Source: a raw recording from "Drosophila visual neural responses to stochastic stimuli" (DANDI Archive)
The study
The authors manipulate ion channel expression in single cell types of the fly's motion-detection circuit and ask how the timing of excitatory and inhibitory inputs relates to the speed tuning of the direction-selective T4 (light-edge) and T5 (dark-edge) neurons.

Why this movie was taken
One of many recordings made to compare T4/T5 responses across genotypes. By its label, this living female is a genetic control: it carries the RNAi transgene against the calcium channel cacophony (cac), with no target cell type. T4 and T5 express GCaMP6f (brighter when calcium rises); optic lobe, two-photon, 930 nm. Left: fluorescence, fixed contrast. Right: dF/F against each pixel's 25th percentile in the clip (black -61.4%, white +577.8%), dim pixels damped. The session included random gratings, but the stimulus and its timing in this clip are not stored. Excerpt: raw frames 1-780 of 12762, 4 averaged per frame, about 0.31 s apart, 0-59.69 s (assuming 13 Hz; the series header says 3 Hz). Scale and orientation unknown. Black margins and jumps can come from motion correction; horizontal stripes or uniform flicker are probably stray stimulus light. Bleaching is uncorrected. The clip was not chosen for its content.

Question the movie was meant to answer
Does calcium in T4 and T5 neurons of this control fly change during the visual stimulus session, and if so where and when?

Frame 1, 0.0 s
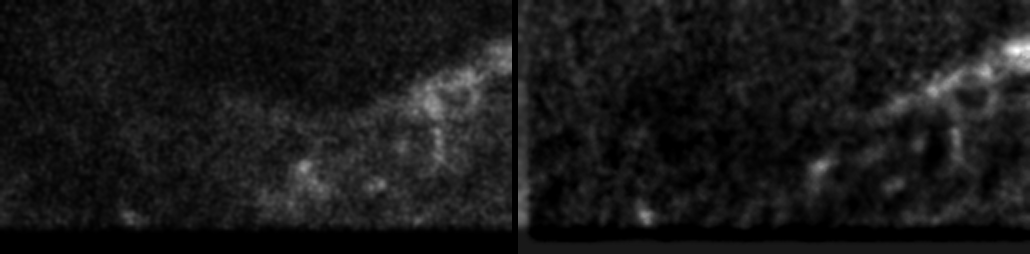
T4 and T5 neurons are the first direction-selective cells in the fly's motion pathway. From other work, T4 dendrites in medulla layer 10 compare inputs signalling brightening at neighbouring points in space, while T5 dendrites in the lobula do the same for darkening. Excitation and inhibition arriving with different delays make each cell favour one direction, and their axons sort by preferred direction into four lobula plate layers. Depolarization opens calcium channels, and GCaMP6f reports the calcium that enters. Because this control carries the cac RNAi without a target cell type, its channels should be essentially normal, so the session probes the baseline response to moving patterns.

The clip opens with calcium signal concentrated in an oblique band of labelled tissue, probably neuropil or bundled neurites, with a thin process and a few scattered puncta nearby. A ring around a dark centre adjoins the band; it may be a cell body whose nucleus excludes GCaMP, or processes skirting an unlabelled gap. The band, most strongly at its far end, already sits above its own low-percentile baseline, so these neurites may be active now. A different focal plane or early unbleached fluorescence could look the same, and one frame cannot separate them.

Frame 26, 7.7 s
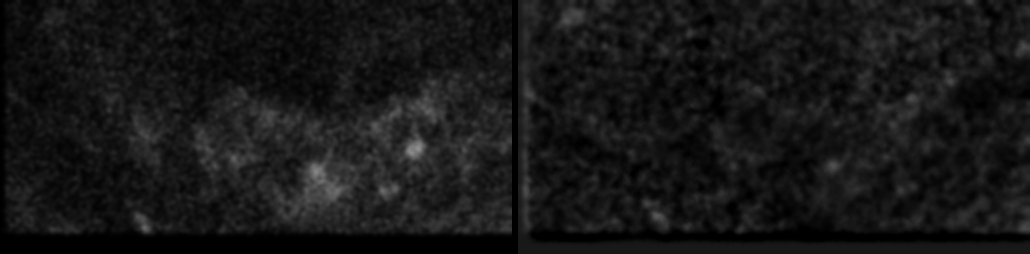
The labelled T4/T5 neurites show no sustained calcium rise over these eight seconds. The opening band fades to near baseline by 1.2 s, which is slow enough for GCaMP6f to unbind calcium. However, the ring and thin process vanish with it, while a broader, two-armed expanse of labelled tissue and a compact bright spot come into view. Calcium decay would dim the same neurites rather than replace them, so the brain probably moved relative to the focal plane; this weakens the earlier reading of the band as active.

From then on the tissue keeps its resting GCaMP fluorescence, with only weak, scattered dF/F fluctuations. The compact spot stays bright without a matching strong dF/F, suggesting dense indicator or steady calcium rather than a new response. By 7.7 s it has dimmed as the tissue shifts again, so movement could explain that too. The quiet might mean that no effective motion is being shown, but the stimulus timing is unknown.

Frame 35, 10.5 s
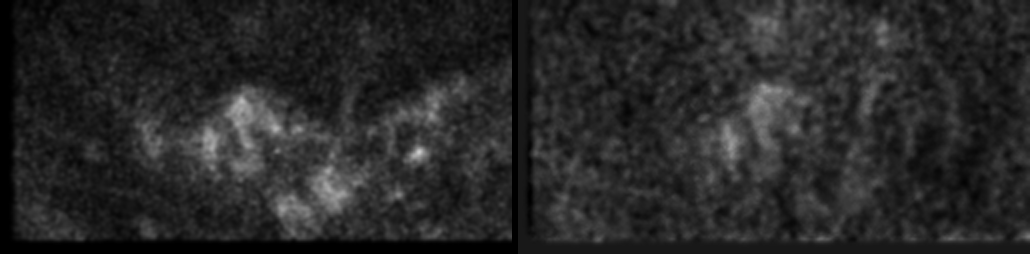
The T4/T5 population now shows its first clear calcium rise, and it is staggered across the tissue. From 8.3–8.6 s a thin branched process across the dark gap and the arm on the compact spot's side rise in dF/F. The peaked inner part of the opposite arm follows from about 8.9 s, climbs to roughly 1.5-fold above baseline (dF/F about +150%) by 10.5 s, and stays high when the process and first arm have faded.

Most of this rise, from 8.6 to 9.8 s, occurs while the neurites and the spot hold their layout, which calcium entry explains better than a change of plane. Movement does intrude at 10.2–10.5 s and could account for the first arm's abrupt drop. Dim tissue outside the neurites brightens too, and other flies given this kind of session brighten at nearly the same time in the clip. A visual stimulus has therefore probably begun, adding some stray light as well as driving the cells.

T4/T5 terminals are retinotopic and sorted by preferred direction, so an edge moving across the visual field would recruit the arms in turn. The stimulus itself is not recorded, so that remains an inference.

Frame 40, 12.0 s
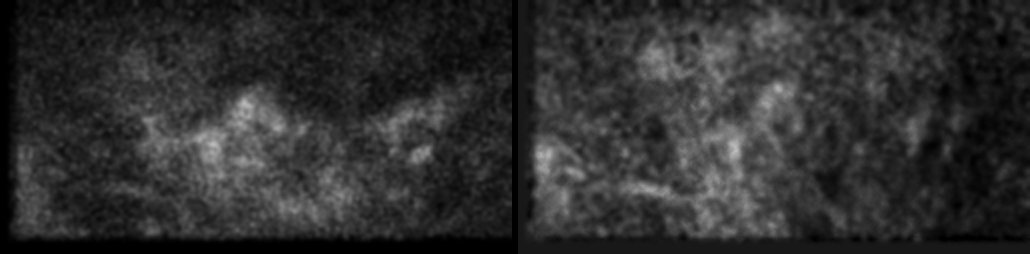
The T4/T5 response spreads outward along the opposite arm while the spot-side arm rises a second time. Around the compact spot, dF/F builds from 10.8 s into an arch, strongest at about 11.4–11.7 s, then falls by 12.0 s. The peaked inner part of the opposite arm stays at about 150% above baseline throughout. Its outer end, quiet until 11.1 s, rises at 11.4 s and is raised more than twofold by 12.0 s, with a new strand beyond it.

The neurites and the spot largely keep their layout from 10.8 to 12.0 s, so calcium entry is a better explanation than a wholesale change of plane. Together with the rises from 8.6 s, the order runs from the spot-side arm through the peak to the opposite arm's outer end in about three seconds. A slowly moving edge would recruit retinotopic terminals in this order, and repeated edges could reactivate the spot-side arm.

A fading patch between the arms and blurring by 12.0 s show that some depth drift is present. The diffuse lift in places without clear neurites is more likely stray stimulus light or out-of-focus fluorescence than local calcium entry.

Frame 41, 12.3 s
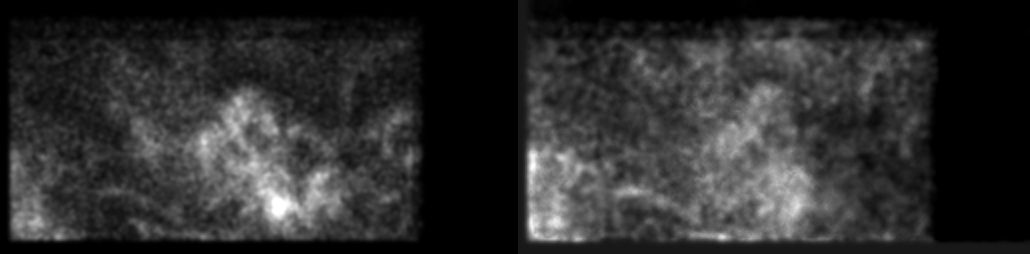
The brain moves sharply in this 0.3 s step, so a new T4/T5 response cannot be read cleanly from it. Motion correction had to displace the image by about a sixth of its width, leaving a wide blank strip. The peaked inner part of the opposite arm, the central neurites, still lands roughly where it was and remains strongly raised. The tissue below it does not match: a compact bright focus with a short branch sits at its base, and a curved thin process is clearer nearby. Sideways correction cannot undo a change in depth, so partly different neurites have probably entered the focal plane.

The base focus has raised but diffuse dF/F and has more than doubled in brightness. The corner tissue beyond the opposite arm, already up at 12.0 s, is brighter still. Some of its gain lies well inside the tissue, and similar corner tissue brightens at about this time in several other flies, so the blank margin alone does not explain it. Calcium entry, stray stimulus light and a new plane may all contribute; a response would have to persist once the tissue settles.

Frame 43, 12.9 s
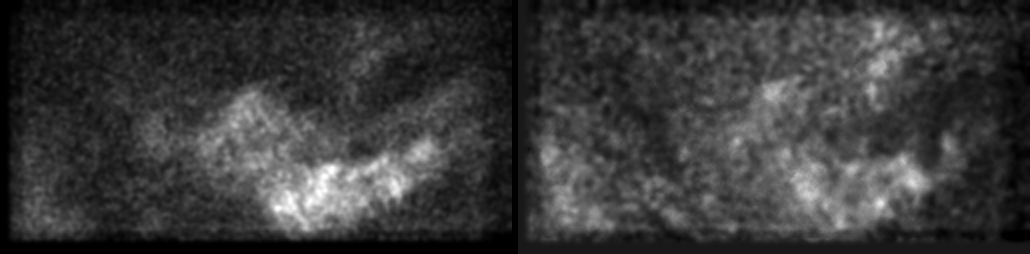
The brain is settling after its jump, and T4/T5 neurites at the central base and along one long arm now carry much more signal, part of which is probably new calcium. The base focus and its short branch brighten first and are strongest at 12.6 s, at roughly three times their fluorescence of 12.0 s. By 12.9 s a broad oblique arm runs outward from them, while the blank margin has nearly closed and the curved thin process has disappeared. Because that margin hid only the outermost tissue at 12.3 s, the arm's inner part was in view then but dim. Its appearance therefore needs either a depth change or calcium entry, and the simultaneous loss of the process favours depth.

Its dF/F is raised but patchy, strongest at the base and partway along the arm, so calcium could add to the shift. The strand across the dark gap gains dF/F again, as it did from 8.6 s, though its low baseline exaggerates small changes. The corner tissue starts to fall gradually, as it would if calcium were being cleared or the plane were drifting back. If the base and central neurites then decay with the layout steady, a T4/T5 response becomes more likely.

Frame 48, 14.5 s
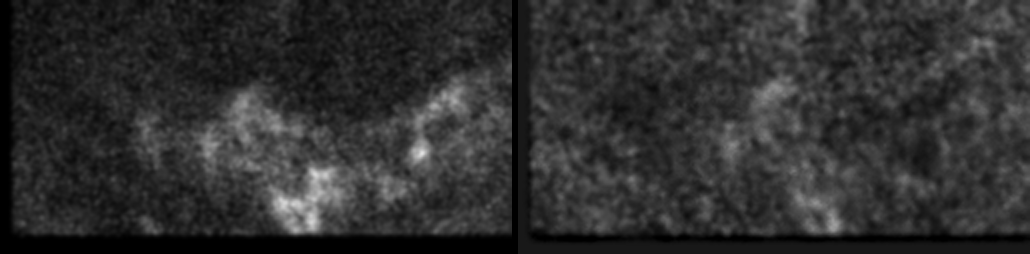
The T4/T5 central neurites and their base are coming down from a strong calcium rise, and at 14.5 s they remain about 140% above baseline. From 13.2 s they hold nearly the same layout while their fluorescence falls smoothly. A time constant of roughly 2.5 s for these two regions is slower than GCaMP6f alone would give, so calcium probably outlasts the first burst or the drive is tapering. Steady layout makes residual drift a weaker explanation.

Meanwhile the brain returns to about its earlier focal plane. By 13.2 s the broad arm has resolved into a thin beaded strand, with the compact spot back on it. Decaying calcium would dim the arm without remodelling it, so its strength at 12.9 s was mainly a depth effect.

A patch beyond the dark gap brightens at 13.5 s, peaks at 13.8 s and is nearly gone by 14.5 s. This could be a brief calcium transient, but the patch narrows and shifts toward the arm as the arm's upper strand strengthens, so neurites passing through focus are at least as likely. The dim tissue also stays brighter than before 8 s, probably from stray stimulus light or out-of-focus fluorescence.

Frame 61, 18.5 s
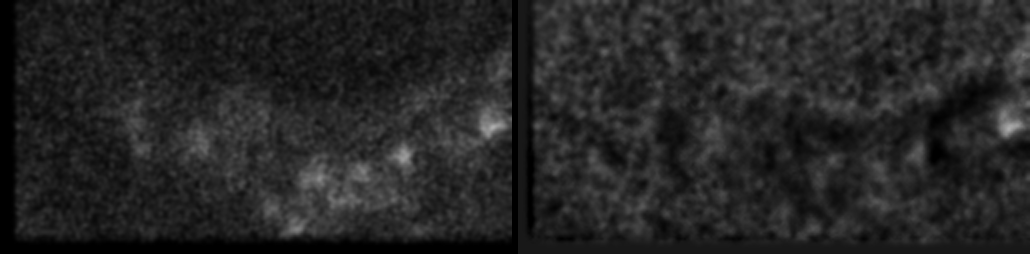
For about three seconds the T4/T5 neurites hold nearly the same layout while their response keeps winding down. The central neurites fall from about 120% to 50% above baseline and their base from 125% to about 60%. This gradual fall in a steady layout fits tapering calcium, perhaps with waning drive, better than a change of plane. It is slower than GCaMP6f unbinding alone. The dim tissue remains uniformly brighter than at the start, so some of the remaining dF/F is probably stray stimulus light.

A punctum between the central base and the compact spot behaves differently. Already raised at the start of this stretch, it holds at about 110–135% through 17.8 s as its neighbours fade. Sustained calcium in one terminal or dendritic branch could do this, although a strand strengthening below the spot-side arm by 17.2 s shows that slight depth drift is present.

At 18.5 s the brain moves again. The base neurites largely vanish, the puncta are rearranged, and the upper arm falls below its baseline beside a newly bright spot at the edge. Such paired loss and gain fits neurites changing places in the focal plane better than a T4/T5 response, though calcium could add to the new spot.

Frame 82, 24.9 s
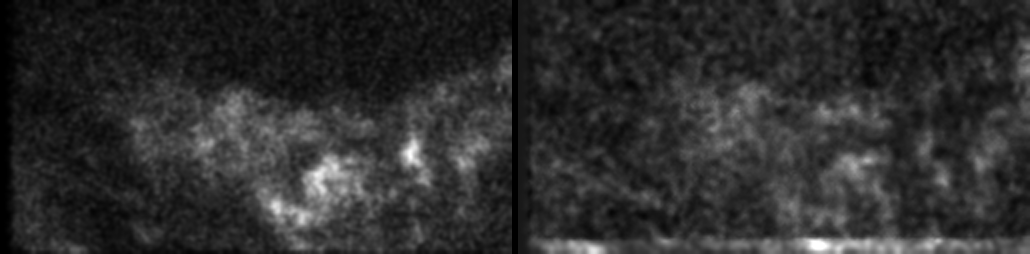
A clear calcium response now sweeps through the T4/T5 neurites, from the outer end of the opposite arm inward. The brain first returns to its earlier plane: by 19.7 s both arms and the compact spot are back, with dF/F still moderately raised and sinking toward baseline by 22.8–23.7 s. This supports reading 18.5 s as a movement excursion.

At 23.7–24.0 s an outer process and the opposite arm's outer end rise, along with neurites outside the compact spot, while the centre stays low. The body of that arm and the central neurites follow at 24.3–24.6 s, and the base brightens from 24.6 s. By 24.9 s the outer end is falling while the centre and base are about 120% above baseline.

The compact spot and its arm keep their layout and position throughout, so a wholesale change of plane is unlikely, although local tilt is not excluded. An edge crossing retinotopic receptive fields would recruit neighbouring groups in this order, and its direction is opposite to the spread at 8.6–12.0 s. Other flies also respond near this time, which points to a shared stimulus. The strong dF/F along the tissue's lower edge is probably a margin effect.

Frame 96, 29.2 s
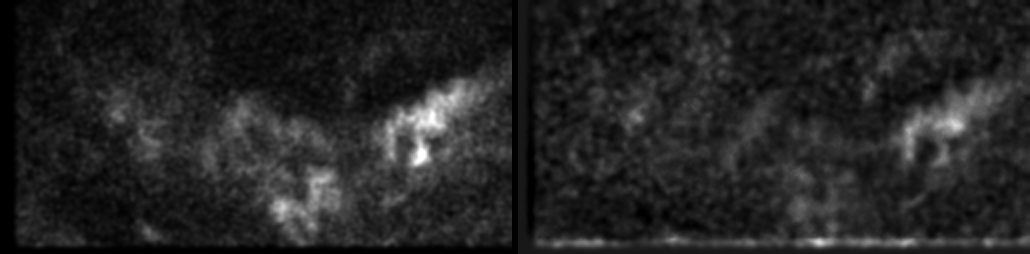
The T4/T5 calcium rise reaches the spot-side arm, which then shows a sustained response. At 25.2–25.5 s the arm's inner segment and then its outer part brighten, completing the inward sweep that began in the opposite arm near 24 s. The central neurites and base do not drop out: they hold at about 100–125% above baseline until about 27.4 s.

From 27.1 s dF/F in the arm builds further into an arch around the compact spot, averages about 180% at 28.3–28.6 s with a bright punctum, and largely persists at 29.2 s. The neurites and the spot keep their layout, drifting only slightly, so calcium entry explains this better than a tilting plane. The spot had risen at 25.2 s, to about 140%, but it declines as the arm climbs, so whole-field stray light is unlikely. The arch recalls 11.4–11.7 s, as repeated drive to the same terminals might produce.

Over the same seconds the central neurites and opposite arm fall. They may simply be recovering after the edge has passed; suppression of oppositely tuned cells is possible but untested here.

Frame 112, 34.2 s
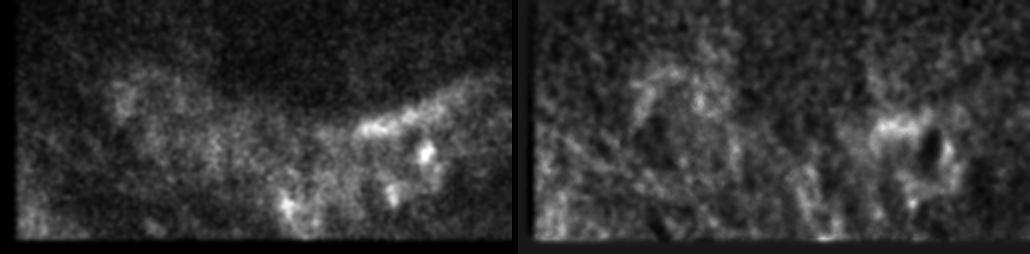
The spot-side T4/T5 neurites finish their calcium response, the whole tissue rests briefly, and a new response begins in the same arm. The arch around the compact spot loses more than half of its dF/F between 29.2 and 30.2 s, and the rest fades by about 32.6 s. The central neurites and base decline with it. The spot and its arm keep their layout throughout this fall, which supports calcium clearing, with the slower tail probably reflecting tapering drive.

By about 32 s nearly all the labelled tissue is at baseline. From 32.6 s oblique strands emerge below the opposite arm, and at 33.2 s a brief patch appears above the spot-side arm. The arm's outer part then brightens about threefold at 33.5–33.8 s, followed by its inner segment, which brightens about fivefold by 34.2 s. This inward order fits an edge crossing neighbouring receptive fields, and other flies also begin to brighten at about this time.

Movement accompanies it. By 34.2 s a second punctum sits below the spot, and a dark hole beside a bright rim shows the stalk and spot displaced sideways. The spot is still recognizable, however, so displacement alone does not explain a rise this large.

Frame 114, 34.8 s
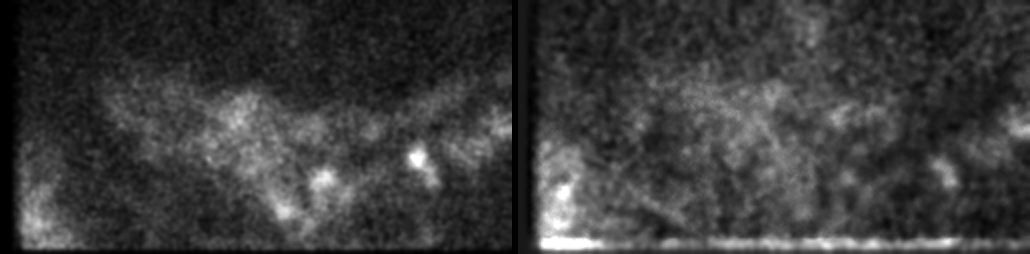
The T4/T5 response probably moves from the spot-side arm into the central neurites, although the brain shifts during the same step. The arm loses its bright, ragged segment by 34.5 s and is faint by 34.8 s. Its inner end, facing the dark gap, is raised in between, and at 34.8 s the central neurites regain a broad peaked shape, double their fluorescence and gain strong dF/F. That large a gain fits calcium entry better than resting indicator returning to focus, and it continues the inward order seen at 33.5–34.2 s.

Movement is certainly present at 34.5 s. The second punctum below the compact spot vanishes, and a different rounded punctum appears near the central base. GCaMP6f decay could contribute to the arm's dimming, but it cannot create or remove puncta, so some of the neurites sampled have changed. The dark hole beside the spot fills in, supporting displacement as its cause.

Labelled tissue at the corner beyond the opposite arm gains fluorescence and dF/F in both steps. The gain extends inside the margin, and corresponding tissue brightens near this time in several other flies, so a stimulus-linked rise is plausible there.

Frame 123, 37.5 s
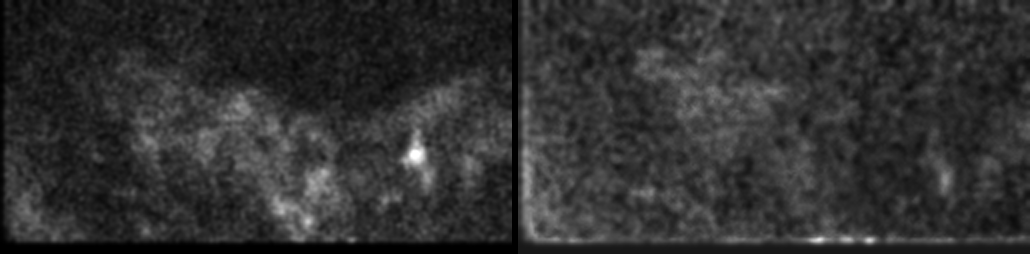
The T4/T5 calcium rise reaches the outer end of the opposite arm and then decays as the brain settles. Within 0.3 s dF/F rises along the arm's upper edge beyond the central neurites, and the outer end peaks at 35.4 s. This completes an ordered spread that began in the spot-side arm at 33.5 s and crossed the tissue in about two seconds, as a moving edge crossing retinotopic receptive fields might do.

From 35.7 s the arm, central neurites and compact spot largely keep their layout, so the fall reflects declining calcium better than another plane change. The outer end falls with a time constant near 1.7 s and still keeps about two-fifths of its peak at 37.5 s; the central neurites fall more slowly. The dim background stays nearly constant meanwhile, so loss of stray light does not explain the decay.

A small beaded cluster beyond the compact spot is raised at 36.3–36.9 s and weaker by 37.5 s. Later activity in a different retinotopic group is possible, but so is local drift. The corner tissue loses much of its dF/F over the same seconds, as a transient there would.

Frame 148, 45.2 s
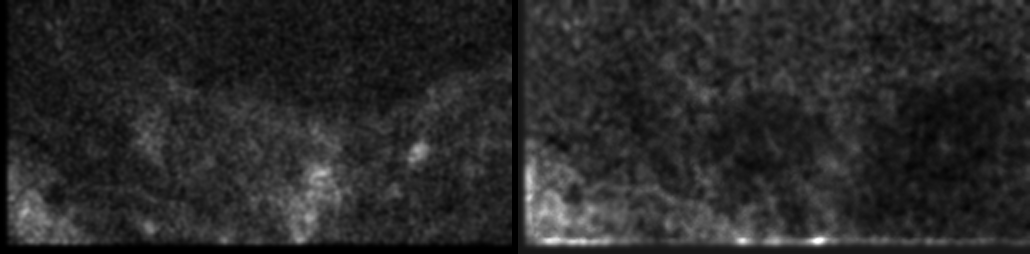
The T4/T5 population shows no convincing new calcium response here. By about 38.8 s the opposite arm no longer stands out from the diffusely raised background, so the decay noted earlier is nearly complete. A small focus beside the compact spot fades by 40.0 s. Neurites beyond the spot rise briefly at 40.0 s and are low again by 41.2 s, a possible but weak local transient. The dim background itself stays raised and steady, as it does at this time in other flies; constant stimulus light without effective motion would fit such a quiet plateau.

The slower change is probably the brain drifting in depth. The compact spot loses its stalk and dims, and the surrounding spot-side neurites sink to or below baseline as the opposite arm thins. Meanwhile the corner tissue brightens from about 39.4 s and stays raised, and a thin process emerges from it by 42.8 s. Such opposed changes over several seconds fit an exchange of neurites in focus better than GCaMP6f transients, and bleaching alone would not brighten the corner. The corner gain reaches well inside the tissue, so it is not just a margin effect, though sustained calcium remains possible.

The central base persists, with only a weak, broad dF/F plateau between about 40 and 43.4 s.

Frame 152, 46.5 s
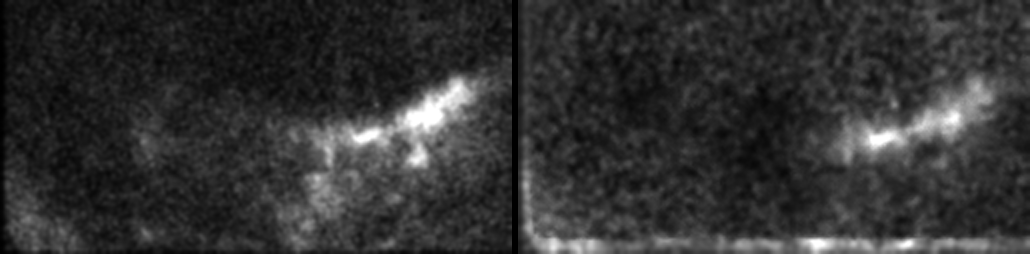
The T4/T5 neurites of the spot-side arm undergo a strong, fast calcium rise. Fluorescence gains first in the arm's outer part at 45.8 s, spreads along it at 46.2 s, and by 46.5 s includes the inner segment near the central neurites while the outermost end has begun to dim. The arm's outer part reaches about seven times its earlier level above background and its inner segment about six times. This inward progression takes under a second. It fits an edge sweeping across retinotopic receptive fields and depolarizing neighbouring columns in turn. Other flies also brighten close to this time, so a shared stimulus is likely even though its identity is unknown.

The compact spot stays recognizable and nearly in place and gains far less than the arm, arguing against stray light or a simple plane change. When this arm was in view at 19.7–22.8 s its dF/F was modest, so refocusing alone should not raise it this much.

Movement makes a smaller contribution: the spot's stalk reappears, the central base dims and the corner fades from 45.5 s, supporting slow drift for its earlier gain.

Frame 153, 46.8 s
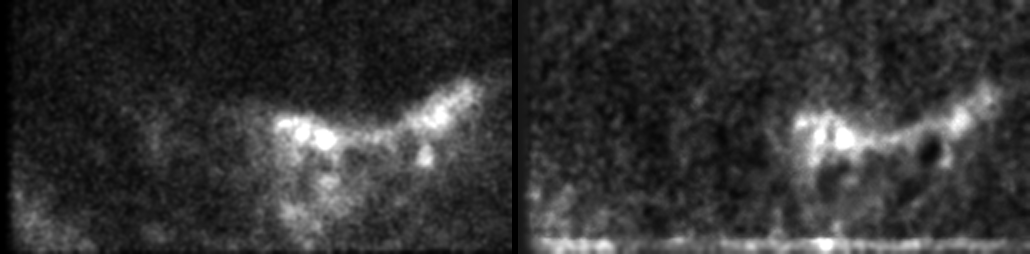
The calcium rise reaches the central T4/T5 neurites, extending the inward progression seen at 46.5 s. Within 0.3 s the inner end of the central group, facing the dark gap, nearly triples in fluorescence and gains strong dF/F in two foci with a smaller one farther along. The spot-side arm's inner segment, which led a moment ago, falls by less than a third to a thinner strand, and its outer part stays strongly raised but is past its peak. Successive recruitment of neighbouring retinotopic columns by a moving edge fits this order, though the stimulus is unknown.

The brain also moves, but mainly sideways. The compact spot shifts slightly outward with its shape preserved, and the dark hole beside it is the displacement signature seen at 34.2 s. The bright zone advances the opposite way, inward, so this shift cannot produce the progression. A rounded punctum appearing below the central neurites may be activity or a slight depth change. The arm's modest one-step fall is compatible with GCaMP6f beginning to lose calcium, so a tilting focal plane is now the weaker explanation.

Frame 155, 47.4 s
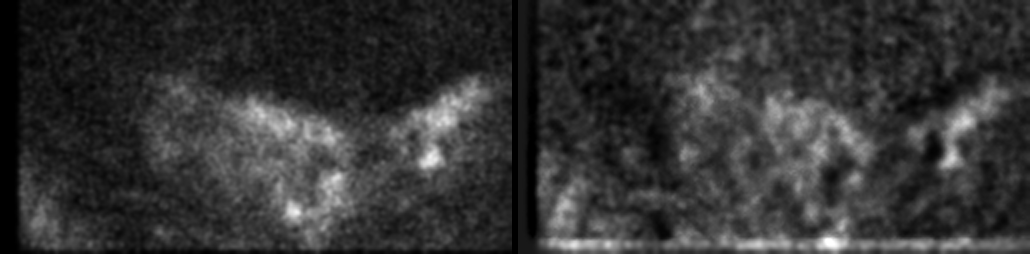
The T4/T5 calcium rise travels on through the central neurites into the opposite arm. At 47.1 s strong dF/F extends outward along the arm's upper edge while the strand to the spot-side arm nearly disappears. By 47.4 s this edge has roughly halved, and a weaker gain appears at the arm's outer end. Together with 45.8–46.8 s, the front has crossed most of the labelled tissue in about one and a half seconds, running in the same direction as at 33.5–35.4 s and opposite to 24–25.5 s. Edges moving across the visual field in different directions would recruit retinotopic terminals in this way, and a tilting plane would not readily repeat or reverse the same sequence.

Movement still distorts the picture. The compact spot and its arm blur at 47.1 s and sharpen again as the opposite arm dims, two puncta emerge at the central base, and the blank margin widens. The tissue's outline is kept, however, and the spot returns with its shape, so the displacement is mostly sideways. The steep fall along the upper edge probably combines GCaMP6f losing calcium with a small plane change.

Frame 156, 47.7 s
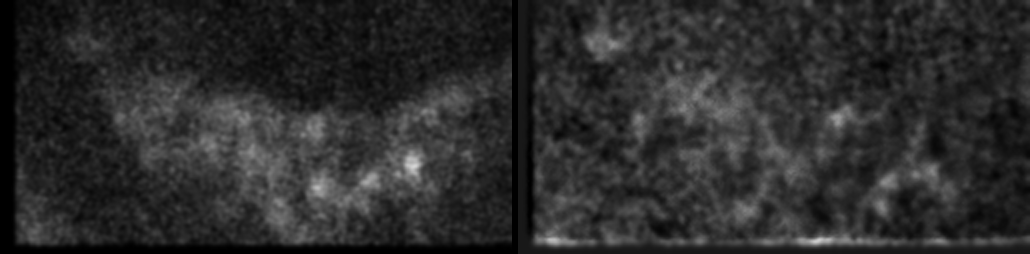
The brain moves in depth at this step, so the T4/T5 neurites now in focus are partly a different set and the end of the calcium wave cannot be followed cleanly. The spot-side arm loses about half of its remaining fluorescence and becomes a smoother, dimmer strand. GCaMP6f decay could contribute to that loss, but it cannot explain why a chain of puncta now links the central base to the compact spot, or why the gap to the central neurites is bridged by diffuse labelled tissue. The chain gains only modest dF/F, as resting indicator entering focus would.

The outer part of the opposite arm is nevertheless at its brightest, broad and weak, and a small patch brightens beyond its end. This is where a wave travelling outward should arrive last, although a low baseline exaggerates small gains there. The spot-side arm had been falling steadily since 46.5 s and was strong at 47.4 s only because its initial rise was so large. Its late strength therefore does not contradict a one-way sweep.

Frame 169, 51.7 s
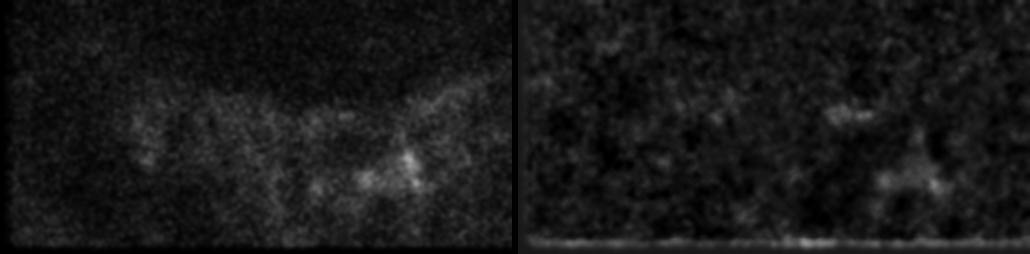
The T4/T5 neurites at the inner end of the opposite arm, facing the dark gap, probably undergo a local calcium rise lasting over a second while the rest of the tissue recovers. A focus there is strongly raised in dF/F by 49.8 s, peaks at 50.2 s and persists, weaker, through 51.1 s. The layout at 50.5–51.1 s closely matches that at 48.9 s, when this site was weaker and a gain lay farther out along the arm's edge, so refocusing alone explains the focus poorly. Renewed drive to one retinotopic group is possible, but the stimulus is unknown. Dim background falls throughout, as it does at this time in other flies, so stray light is probably waning and cannot explain a local gain.

The spot-side arm follows the brain's movement here. It is bright at 48.3–48.9 s and 50.2–51.1 s, when the compact spot is distinct, and dim at 47.7, 49.8 and 51.7 s, when strands reach from the spot toward the base. The bright phases reach little more than half of the arm's level at 46.5 s, so this alternation does not account for that earlier peak.

By 51.7 s the focus has shrunk to a thin remnant as the spot becomes a triangular patch and the tissue dims, so the end of its decay is confounded with displacement.

